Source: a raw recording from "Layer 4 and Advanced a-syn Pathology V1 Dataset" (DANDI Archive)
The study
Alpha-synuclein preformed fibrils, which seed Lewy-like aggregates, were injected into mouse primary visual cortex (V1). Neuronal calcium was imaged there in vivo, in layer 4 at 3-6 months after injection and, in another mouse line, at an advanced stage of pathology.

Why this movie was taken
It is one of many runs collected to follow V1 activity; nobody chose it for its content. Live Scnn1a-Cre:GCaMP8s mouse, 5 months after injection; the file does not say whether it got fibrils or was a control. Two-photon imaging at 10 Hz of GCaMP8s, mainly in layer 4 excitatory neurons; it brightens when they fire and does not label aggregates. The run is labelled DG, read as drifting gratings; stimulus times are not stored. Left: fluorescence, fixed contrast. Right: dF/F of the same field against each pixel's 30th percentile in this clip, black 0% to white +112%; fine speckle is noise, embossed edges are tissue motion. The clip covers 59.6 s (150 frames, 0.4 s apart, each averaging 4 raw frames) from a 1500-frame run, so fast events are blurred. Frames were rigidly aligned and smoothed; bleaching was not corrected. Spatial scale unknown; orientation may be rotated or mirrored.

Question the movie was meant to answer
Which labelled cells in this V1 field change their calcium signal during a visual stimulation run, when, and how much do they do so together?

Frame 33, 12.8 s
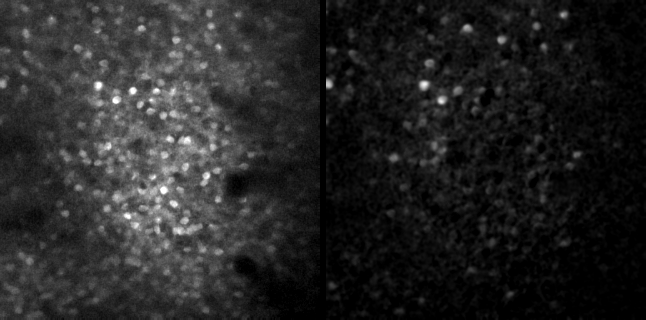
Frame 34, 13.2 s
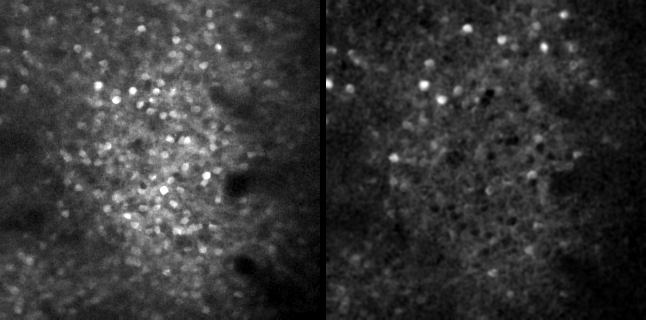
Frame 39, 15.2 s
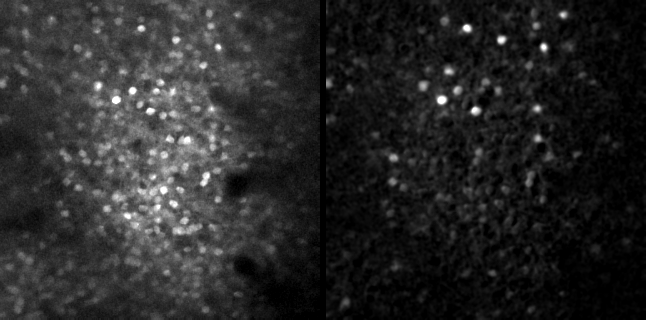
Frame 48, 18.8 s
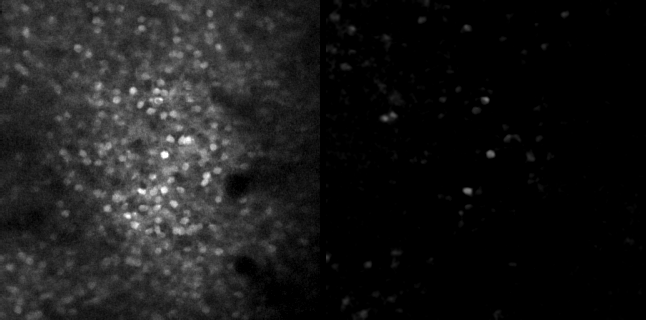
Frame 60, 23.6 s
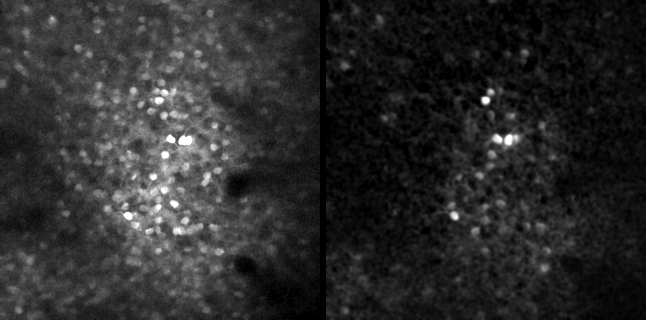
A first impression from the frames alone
The same upper-left trio returns about 46-48 s later, again while the central group is dark. Seen: three neighbouring upper-left somata bright at 12.8-13.2 s are bright again in the same positions at 59.6 s. At both times the upper-central cluster and central pair are no brighter than, or darker than, the neuropil; at 28.0 s the pattern is reversed. One member of the trio is itself a dark spot at 56.0 s, so it swings from below its surroundings to strongly active within 3.6 s. Inference: a stimulus condition may have recurred. About 12 cycles of 4 s would separate the two events, which a 12-condition block would give. Alternatively the network switches spontaneously between competing assemblies. One recurrence cannot decide.

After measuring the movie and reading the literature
Some upper cells light up again 46 s later
In a one-minute recording of mouse visual cortex, 8 of about 24 nerve cells that were bright at 13 seconds were bright again at 59 seconds, but this much overlap is common between distant moments of the same recording, and one of the three highlighted cells was a different neighbour.

The test that matters most counts against the finding. In this clip, 6 of the 20 most active cells at 13 s are also among the 20 most active at 59 s, but 12% of all moment pairs at least 8 s apart, and 20% of those at least 40 s apart, overlap as much. The decisive test, matching to logged grating directions across the full run, cannot be done because stimulus times are not stored.

Something does return. Eight of 335 cells are active at both times where 1.65 would be expected from independent cells, and the five best distant matches to the first pattern fall in the last two seconds, though with correlations of only 0.23-0.33. Three of the eight were clearly quieter throughout the interval. The second event is cut off by the end of the clip.

The same trio does not hold as described. One of the three spots is surely the same cell. The uppermost is replaced by a source about 6 px away, and the third is a blend of two overlapping sources that change in opposite directions. The cell dark at 56.0 s is at its own low, yet brighter than its neuropil; the darkness comes from the dF/F baseline.

Central cells are at rest, level with neuropil, at both times. Active suppression is untested. Opposition between the groups is -0.49 overall and -0.48 in the first 10 s, but +0.11 outside the windows that defined them and +0.57 after 40 s.

A roughly 4-s cycle is supported by soma counts: 69, 50, 27 and 12 locked cells in four DG runs against 2 and 0 in two spontaneous runs. The global signal separates them less well: the weakest DG run (14x) hardly exceeds one spontaneous run (11.7x). A 12-condition, 48-s block is not established. None of three other DG runs shows a comparable return, and one of two spontaneous runs does at the population level, with fewer shared top cells. The main movie does have the largest late overlap of the six.

Focus change may contribute: both ambiguous spots shift the same way, and some slow change lies away from active cells. The central group's 4-s modulation argues weakly for firing, since it exceeds neuropil in 13 of 15 cells but only slightly.

The nearest paper opened is PMC11015011, where V1 groups recur with others inactivated. This single partial return adds nothing established to it. No source paper was found. The mouse's treatment is unknown, so nothing here bears on fibrils.

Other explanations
1. A stimulus condition recurred after about 12 x 4 s (about 18%). For: the 4-s cycle; the main movie's 4-s-binned similarity is raised at 40-48 s lag (z 6.3, 8.0, 3.9; S only -0.15, 0.00, 0.03). Against: other DG runs at 48 s have z -7.9, -2.8, +2.0, while a spontaneous run has 5.4; event-1 group power at 4 s is 6.5% against 5.7% for a flat spectrum, though 4 of its 6 strongest cells have 16-22%. A random order predicts no fixed lag, so this is not excluded. The needed test, alignment to logged directions, cannot be run.
2. Competing, mutually suppressing assemblies (about 7%). For: r -0.49 overall, -0.48 in 0-10 s. Against: +0.11 outside the defining windows, +0.57 after 40 s. Suppression below rest is untested.
3. Slow focus change (about 15% as main cause). For: two upper spots both change to a source slightly lower in the picture, their ratios covary (r 0.63); slow change persists >12 px from active ROIs (shared SD 25% of texture). Against: the two events match only weakly there (S 0.09) and event 2 is not opposite to the central state (-0.007); the central group has a 4-s modulation exceeding its neuropil in 13 of 15 cells, and 0.25 Hz as its largest peak in 10 of 15, but this is only about 7% of signal against 5% in neuropil, so it weakly argues for firing. Quiet structure r 0.94-0.96. No z-stack, so undecided.
4. In-plane motion: rejected as main cause, <=0.55 px.
5. Averaging or excerpting. 4-frame averaging and 0.5-px smoothing cannot create the event, but single-plane imaging merges neighbours (the trio error), the 30th-percentile dF/F makes often-active cells look dark, and the 600-of-1500-frame excerpt cuts event 2 and allows only one test of a 46-48 s gap.

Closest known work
PMC11015011 (opened, passages read; nearest): in awake mouse V1 layer 2/3, gratings recruit recurring active 'onsembles' together with specifically inactivated 'offsembles'. Same: a group returns while another is off. Different: logged directions, many trials; here one incomplete return, mainly layer 4-targeted cells, inactivation untested. Left as new: nothing established beyond the labelled cell population.
PMC8376248 (opened, passages read): V1 layer 2/3 ensembles in spontaneous and evoked activity, some stable over weeks. Different: tracked cells, many recurrences.
PMC8643497 (opened, passages read): striatal a-syn fibrils raise whisking-associated pairwise correlation in S1, not stationary correlation. Different area, measure and known groups.
PMC4338011 (not opened; abstract): V1 ensemble patterns awake and under isoflurane; a lead only.

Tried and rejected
- Independence and circular-shift nulls: frame 34-150 similarity 0.316 exceeds the shift null (max 0.148) but is at the 97th percentile of real distant pairs; by top-20 overlap it is at about the 80-88th. Real pairs are fairer because they keep shared slow modulation.
- Lag z-scores: inflated; a spontaneous run reaches 5.4, so they cannot identify a stimulus.
- Same cells in mouse 1305's other runs: rec_16239180 does not register (r 0.10); rec_16239190 registers (r 0.57; 0.66 after warp) but the marked trio and central somata do not line up with bright cells.
- Central group's 4-s power as proof of firing: 62% of 0.1-1 Hz power, but the amplitude is small and the neuropil shares it, so it is downgraded.
- Quiet-pixel focus test: mixed.

